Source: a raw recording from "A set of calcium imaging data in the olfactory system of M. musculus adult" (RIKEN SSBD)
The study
Two-photon GCaMP imaging of sensory neuron cell bodies, their axon terminals in olfactory bulb glomeruli, and mitral/tufted cells in living mice. The collection was made to compare activity during nasal airflow (natural breathing, artificial sniffing or continuous flow) and during odors at several dilutions.

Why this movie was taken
It is one odor trial, butyric acid 1:100 (inferred from the label), in a tracheotomized mouse with artificial sniffing, one cycle per 0.6 s (inferred). GCaMP3, brighter when calcium rises, is in mitral/tufted cells, probably dendrites in glomeruli (inferred). Both panels show the same 449 x 24 µm strip, 0.66 µm per pixel. Top: fluorescence in gray. Bottom: dF/F against the 48-53 s mean, blurred by 4 µm; black no change, red +30%, yellow +80%, white +150% or more, blue -25%, cyan -50%. The 273 frames are 0.102 s apart, each the mean of 3 scans, covering 48.0-75.8 s of an 81 s recording. Exposure lasts 12 s; onset near 55 s is inferred from other trials, not recorded. There is no breathing trace and no motion or bleaching correction, so tissue shifts can mimic signal changes.

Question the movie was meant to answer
Does calcium signal in this strip change around the odor exposure, and if so where, when, in which direction, and with any sniff-related rhythm?

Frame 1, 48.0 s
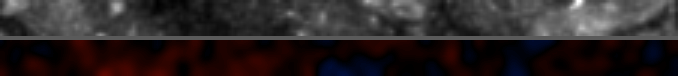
Mitral and tufted cells, the output neurons of the olfactory bulb, each normally send one apical dendrite into a single glomerulus, where axons of sensory neurons sharing one odorant receptor release glutamate onto it. The mottled patches of GCaMP3 fluorescence, with darker gaps between them and a few compact bright spots, are probably dendritic tufts in neighbouring glomeruli, though so narrow a strip cannot give their outlines. Depolarization and spiking let calcium into these dendrites, while periglomerular and granule cells inhibit them, so an odor can raise or lower the signal. Because the trachea is bypassed, a pump rather than breathing draws air through the nose every 0.6 s. In other work, airflow alone can drive sensory neurons, partly mechanically, so a sniff rhythm may exist before any odor. Butyric acid will test which glomeruli are excited, suppressed or unaffected.

At 48.0 s, probably about 7 s before odor, the tufts appear to be at rest. Signal is weakly above the baseline mean over much of one half of the strip and slightly below it in small patches elsewhere, with no strong focal response. These deviations could reflect a sniff phase, spontaneous activity, noise or slight tissue movement; one frame cannot separate them.

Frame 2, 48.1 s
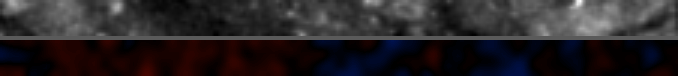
The mitral and tufted cell dendrites remain at rest, with no tuft showing an odor-like response in this 0.1 s, about a sixth of a sniff cycle. The same half of the strip stays about 3% above its baseline mean, while the small below-baseline patches in the other half change shape and spread slightly. One of the regions that dips is a compact cluster of bright dendrites, cut by the strip's edge, between the middle tufts and the far half.

Speed alone cannot separate calcium from noise here. GCaMP3's half-decay after calcium removal is near 0.13 s at body temperature, about one frame (inferred from PMC4630588), so a dendritic signal can fade noticeably between frames. A broad, shared elevation that carries over is more likely to be real than tiny scattered patches, many of which are probably photon noise. Persistence alone does not prove activity, because a small tissue shift or slow bleaching could also keep a wide region above the mean. A sniff-driven signal would have to return every 0.6 s, about six frames.

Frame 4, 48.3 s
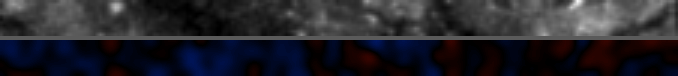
The dendrites in the half of the strip that had been weakly elevated now fall together, from about 3-4% above their baseline mean to about 4% below it, probably the trough of a pump cycle. The bordering cluster of bright dendrites dipped first, to about -7% at 48.2 s, and stays low. Parts of the far half move slightly above baseline, but its average changes by only about 1%. Slow bleaching, which the last note allowed as a cause, cannot reverse a signal in 0.2 s.

Because the change is shared over perhaps 200 µm, independent photon noise is an unlikely sole cause. Calcium falling together in many tufts between pump strokes would fit, and GCaMP3 is fast enough to follow a swing this small. Tissue movement is the alternative, but the bright dendrites hold their places to within about 0.3 µm and the structured far half barely changes, so only a local focus shift would do. If sniffing drives it, the elevation should return near 48.6-48.7 s.

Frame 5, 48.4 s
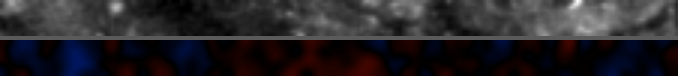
The mitral and tufted cell dendrites still show no odor-like response about 7 s before the probable onset. Calcium signal in the middle tufts rises to about 3% above baseline, and the bordering cluster and dim stretch recover from -4 to -6% to about zero within one frame. Tufts toward one end go from weakly above to slightly below, while the opposite end stays patchily below. Resting fluorescence looks essentially unchanged, and the bright spots keep their places.

A small calcium rise this fast is possible for GCaMP3. The recovering region is the same broad one that dipped together, which suggests the start of a new upswing there, with the tufts at the opposite end lagging. Such lags could reflect glomeruli active at different sniff phases. The scattered changes toward the far end are small and average out to about 1%, so photon noise explains them without any opposite swing of calcium or tilt of the tissue. This recovery comes earlier than the 48.6-48.7 s expected for a whole cycle, but an upswing that begins at 48.4 s could still peak on time.

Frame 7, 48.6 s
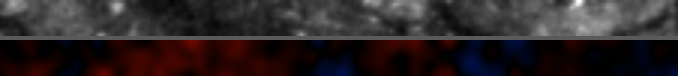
Calcium signal in the dim stretch of mitral and tufted cell dendrites returns to about 5-6% above baseline, about 0.5-0.6 s after its first elevation. The bordering cluster peaks with it, at about +7% at 48.5 s, and the rise reaches toward the near end by 48.6 s, where the below-baseline patch fades. A patch of the middle region, meanwhile, drops below baseline.

The high-low-high sequence fits one 0.6 s pump cycle. If it is neural, airflow probably excites sensory neurons at each pump stroke, with glomeruli differing in strength and latency; in other work with artificial sniffing or steady airflow, sensory axons in about half of glomeruli responded to air alone (PMC13116878). Movement is a weaker explanation than before, because the swing is confined to one part of the strip while bright dendrites stay in place and the far half remains almost flat, although a local focus shift is not excluded. One return cannot establish a rhythm, so another rise near 49.1-49.2 s is the test.

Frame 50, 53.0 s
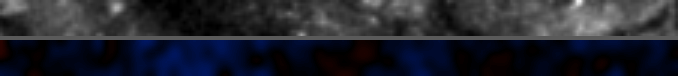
The mitral and tufted cell dendrites keep up a sniff-paced rhythm about 2 s before the probable odor onset. The predicted rise at 49.1 s came, and swings have continued every 0.6 s, strongest in the bordering cluster (about 14% peak to trough) and clear in the dim stretch. The weak, widespread dip at 53.0 s is a low phase of this rhythm, since similar dips occur at 52.4-52.5 s. Between those lows, signal in the middle tufts climbs from 52.6 s, peaks near 52.8 s and is almost gone by 53.0 s, and the dim stretch rises around 52.7 s.

This is probably airflow-driven calcium. The rhythm belongs to particular regions and is nearly absent from the bright, structured far half (about 0.5% or less), while the tissue shows no sideways movement at this period, and its decay is within reach of GCaMP3. A purely local focus shift remains possible.

The middle tufts also change slowly: they sink about 8% below baseline from roughly 49.8 to 51.4 s and then recover to about 6% above, with no displacement. This may be a spontaneous dip in input or excitability. Any odor response must outlast or exceed these swings.

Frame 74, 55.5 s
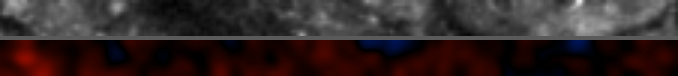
Most of the mitral and tufted cell dendrites show a weak calcium signal rise at 55.5 s, about 0.5 s after the inferred odor onset, probably the first sign of an odor response. The preceding sniff cycle resembles the baseline: a broad low at 54.8-55.0 s, then middle tufts peaking around 55.2-55.3 s and fading, in step with the earlier 0.6 s rhythm. Signal then jumps within one frame across nearly the whole strip, including the dim stretch that was low just before.

The first odor-laden sniff could do this if butyric acid recruits sensory neurons feeding several glomeruli. The tufts at one end rise most, to about 10%. They lie beside a dark gap, where movement can mimic calcium entry, but the tissue has not visibly shifted.

The bordering cluster of bright dendrites does the opposite. It peaked about 5% above baseline at 55.1 s, and now falls to about 5% below while its neighbours rise. One frame cannot separate this from the cluster's usual trough, so the test is whether it recovers with the next upswing, near 55.7 s. A rise elsewhere that outlasts the next sniff cycle, to about 56.1 s, would favour odor-driven calcium.

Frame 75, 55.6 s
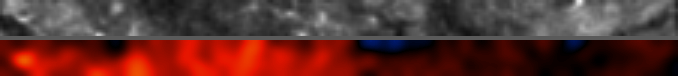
Mitral and tufted cell dendrites across roughly half the strip are now probably responding to butyric acid, about 0.6 s after the inferred onset. Within one frame, GCaMP3 signal there climbs from barely above baseline to roughly 25-50% above it in the brightest parts, well beyond the earlier sniff-related swings, and resting-level fluorescence in the dim stretch visibly brightens. The other half stays only weakly elevated.

The active region spans over 200 µm, enough for several glomeruli, so sensory neurons with different receptors probably deliver glutamate to neighbouring tufts almost together, as a strong odor can. Out-of-focus dendrites may blur the borders between them. The rise now includes tufts far from the dark gap that made the end region suspect at 55.5 s, and the tissue has not shifted sideways, so movement cannot explain it.

The bordering cluster stays about 5% below baseline as its neighbours surge, with a sharp edge between them. Lateral inhibition, or an odor that lowers this glomerulus's own sensory input, could do this, and its usual upswing is due within 0.1-0.2 s. The dip beside the brightest spot shrinks, weakening the case for suppression there. Persistence past 56.1 s remains the test for the excitation.

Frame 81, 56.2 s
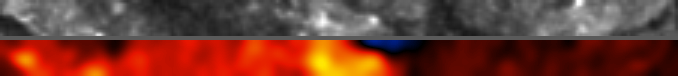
The mitral and tufted cell dendrites pass the persistence test: in about half the strip, calcium signal peaks near 55.8 s, dims over 0.3 s, yet remains roughly 30% above baseline at 56.1 s. Butyric acid is therefore the likely driver. The compact bright dendrites brighten and dim in place, and this gradual decay suits GCaMP3.

At 56.2 s, tufts beside the unresponsive half surge again to about 70-80%, while the dim stretch hardly rises. One pump cycle earlier, the dim stretch had led and these tufts followed by up to 0.1 s. The next odor-laden sniff probably reaches these tufts sooner, perhaps through stronger sensory input or weaker inhibition. The same reversal of order occurs in three other trials of this field, so it is unlikely to be chance.

The other half rises only slowly, to about 10%, across a sharp border, suggesting glomeruli whose receptors respond poorly to this odor, or out-of-focus light from responders. The bordering cluster has missed its upswing near 55.7 s, when it would usually exceed baseline by 5-10%, and sinks to about 8% below by 56.0 s. Its earlier dips were ordinary pump-cycle troughs that always recovered, so this is probably odor-evoked suppression.

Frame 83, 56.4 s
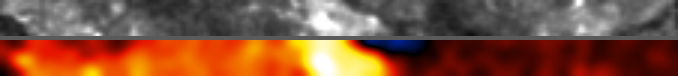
Butyric acid's second sniff-linked surge now drives the mitral and tufted dendrites beside the unresponsive half much harder than the first. Over three frames, GCaMP3 signal there climbs from roughly 70-80% to about 150% above baseline at its core, where the map saturates, so the true peak may be higher. The tufts brighten in place while the other half stays only weakly elevated, which argues against sideways or whole-field movement.

The dim stretch does join this cycle: it barely changes at first, then rises from about 30% to about 50% by 56.4 s, so it now lags rather than leads. Its smaller increase could mean weaker sensory input or stronger inhibition. In the strongest tufts, calcium left from the first sniff probably adds to new entry, and GCaMP3's steep calcium dependence may exaggerate the growth.

The bordering cluster misses a second upswing: at the phase when it used to rise above baseline, it stays a few percent below, and more at its core, where less light spreads in from the excited tufts. It does not deepen in step with them, so a common block of its own input or output fits as well as inhibition graded by their activity.

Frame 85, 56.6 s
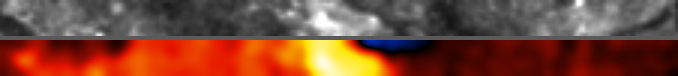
The second sniff-linked surge is now ebbing in the responding mitral and tufted cell dendrites, but calcium stays well above its pre-odor level. Over 0.2 s, signal in the dim stretch slips gradually from about 50% to 30-40% above baseline, while the strongest tufts lose only their saturated core and still exceed 100%. Peaks near 55.8 and 56.4 s are one 0.6 s pump cycle apart, so glutamate input from sensory neurons probably comes in pulses, with pumps and exchangers clearing calcium between them. Calcium clearance and GCaMP3's decay are slow enough to carry residual signal into the next sniff, expected to lift it again from about 56.8 s.

At the far end, part of the tissue falls faster, to perhaps 10-15%, while nearby dendrites remain elevated. Weaker drive or local inhibition could do this, as could slight movement. The bordering cluster stays below baseline while its neighbours are high and while they fade, so its suppression outlasts individual sniffs. Only a shallow remnant of its airflow rhythm remains, as if butyric acid both lowers and flattens the drive to this glomerulus.

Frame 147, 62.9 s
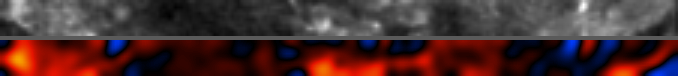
The mitral and tufted cell dendrites have settled from a large initial burst to a smaller, steady, sniff-paced response while butyric acid is probably still present, about 8 s after the inferred onset. Most of the fall came within about 2 s of the 56.4 s peak. The dim stretch, which had matched the middle tufts on the first sniff, is now within a few percent of baseline. The middle tufts still pulse on every pump cycle, by about 20% peak to trough against 8% before odor; in the latest cycle they drop from about 30% at 62.4 s to 12% at 62.8 s and begin to recover at 62.9 s.

Sensory neuron adaptation, inhibition of their terminals and recruited periglomerular or granule cell inhibition could all produce the decline. A uniform fall in odor concentration is less likely, because the pulses hold roughly steady from about 58 s, with brief larger ones near 60.6-61.2 s.

The tissue also jumped by about 4 µm at 58.1-58.5 s. Rises and dips paired at edges, including in the previously unresponsive half, are therefore mostly displacement, and it exaggerates the lasting elevation of the end tufts. The decline began before this shift, so movement does not explain it. Allowing for the shift, the bordering cluster is still roughly 10% below baseline.

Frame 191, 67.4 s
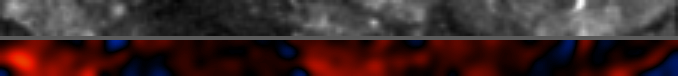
The mitral and tufted cell dendrites keep responding to each sniff until about 12 s after the inferred onset, and so near the expected end of butyric acid. The dim stretch stays close to baseline, and the middle tufts fluctuate between roughly 15% and 30% above it on average, and higher at their core. The strong initial drive has not returned, which fits sustained adaptation or inhibition. Because the pulses have held roughly their size since about 58 s, a slowly falling odor concentration is unlikely.

The middle tufts dip near 67.0 s, peak around 67.2 s and fall by 67.4 s. That peak matches the 0.6 s timing of the 55.8 and 56.4 s surges, so sniff-driven input persists, and their drop is about as fast as GCaMP3 allows. Tufts toward the near end pulse in the same rhythm.

The tissue moved back by about 2 µm near 63.9-64.4 s, leaving roughly 2 µm of its displacement, so paired rises and dips at many edges have weakened. The drop in the end tufts since 62.9 s is mostly this realignment rather than lost calcium. The bordering cluster is still, on average, at or below baseline. No odor-offset response is evident yet.

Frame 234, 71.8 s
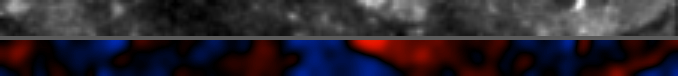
The glomeruli in this strip switch roles when butyric acid ends, at about 67.4-67.5 s. The middle tufts miss their next pulse, cross baseline by 67.8 s and settle about 10-15% below it, while the dim stretch and the near-end tufts return to within a few percent of baseline. At the same moment the bordering cluster, held down during odor, springs up: it is about 20% above baseline at 67.6 s and peaks near 45% at 68.3 s. It then pulses with each 0.6 s sniff on a slowly declining level, still swinging between about 5% and 25% by 71.8 s.

This is an off-response with rebound. Release from inhibition, or recovery of sensory input that the odor had blocked, would let airflow drive these dendrites again, and rebound excitability could make the first cycles stronger than before odor. In other work, suppressed mitral/tufted calcium usually came with suppressed glutamate input (PMC8059884), so a presynaptic change is a good candidate.

The former responders' dip is probably post-odor suppression: inhibition, after-hyperpolarization or reduced sensory input after adaptation. A focus shift is an unlikely cause, since the tissue moved only about 1-2 µm over these seconds and three other trials repeat both the rebound and the dip.

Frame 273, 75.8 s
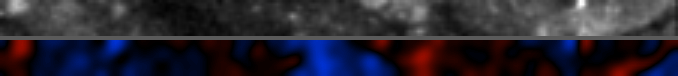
The mitral and tufted cell dendrites are back under airflow alone about 8 s after butyric acid's inferred end, with weak, sniff-paced fluctuations and no odor-like surge. In the latest pump cycle, signal in the bordering cluster is near baseline at 75.2 s, rises to about 15-20% by 75.5 s and fades by 75.8 s, with a weaker swing in the dim stretch. The cluster's rebound has therefore subsided over several seconds toward its ordinary airflow rhythm, and its retreat since 71.8 s also includes a difference in sniff phase.

The former strongest responders stay roughly 10-15% below baseline throughout the cycle, and their sniff-paced swing is smaller than before odor, about 5% against 8%. Such persistence excludes noise and sniff phase, and a dip of the same size follows odor in three other trials of this field, so a chance focus shift is unlikely. It fits prolonged inhibition, after-hyperpolarization or reduced input from adapted sensory neurons, which the movie cannot tell apart. Overall, butyric acid excites some glomeruli, suppresses at least one neighbour, and leaves opposite after-effects in the two.

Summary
Mitral and tufted cells receive glutamate from sensory neuron axons in glomeruli, and local interneurons inhibit them. With the trachea bypassed, a pump draws air through the nose every 0.6 s. Before odor, particular regions already swing at that pace, most clearly a compact cluster of bright dendrites bordering the middle tufts. At 55.5-55.6 s, GCaMP3 signal jumps in about half the strip. Surges peak near 55.8 and 56.4 s, and the middle tufts grow to about 150% above baseline at their core.

The responders then diverge. Within a few seconds the dim stretch is near baseline, while the middle and near-end tufts settle to smaller pulses that recur with each sniff until about 67.3 s. The bordering cluster instead loses its upswings from 55.5 s and stays low. At 67.5-67.8 s, as the 12 s exposure ends, the two swap: the middle tufts fall about 10-15% below baseline and stay there, and the cluster rebounds, peaking near 45% and pulsing for seconds. The tissue jumped about 4 µm at 58.1-58.5 s and partly returned near 64 s, but this explains neither change.

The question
Yes. Calcium signal rises from 55.5 s in about half the strip, strongest in the middle tufts by 56.4 s, and ends at about 67.5 s. It falls in the bordering cluster during odor and in the middle tufts afterwards. Three other trials of this field repeat the excitation, the suppression, the rebound and the later dip. The far half rises only weakly and slowly, to about 10%, which could be weak recruitment or out-of-focus light.

Sniff-related pulsing runs throughout. In the middle tufts it grows from about 8% peak to trough before odor to 20% during it, then shrinks to about 5%. The pre-odor rhythm is probably airflow-driven calcium, since the far half lacks it and the tissue shows no matching sideways movement, although there is no pump trace and focus shifts were not measured. Many paired dips at edges between 58 and 64 s are displacement.

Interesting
1. A glomerulus next to the strongest responders is suppressed by butyric acid and rebounds at its end. Lateral inhibition could do this, but so could reduced sensory input; elsewhere, suppressed mitral/tufted calcium usually came with suppressed glutamate (PMC8059884). Confidence is high for the effect and low for the cause. Imaging glutamate or sensory terminals in the same glomerulus, with and without GABA receptor block, would separate them.

2. Response order changes between sniffs: the dim stretch leads by up to 0.1 s in the first cycle, but the middle tufts lead and grow in the second. Facilitated drive, shifting inhibition or residual calcium could cause this. Confidence is moderate, because all four trials show it but frames are 0.1 s apart. Faster imaging aligned to the pump, over several concentrations, would test it.

3. Adaptation differs between glomeruli: the dim stretch fades almost fully, while the middle and near-end tufts keep pulsing and the middle tufts undershoot after odor. Receptor-specific adaptation or local inhibition could explain it. Confidence is moderate, since movement inflates the end tufts. Motion-corrected volumetric imaging with a calcium-insensitive reference would give true amplitudes.

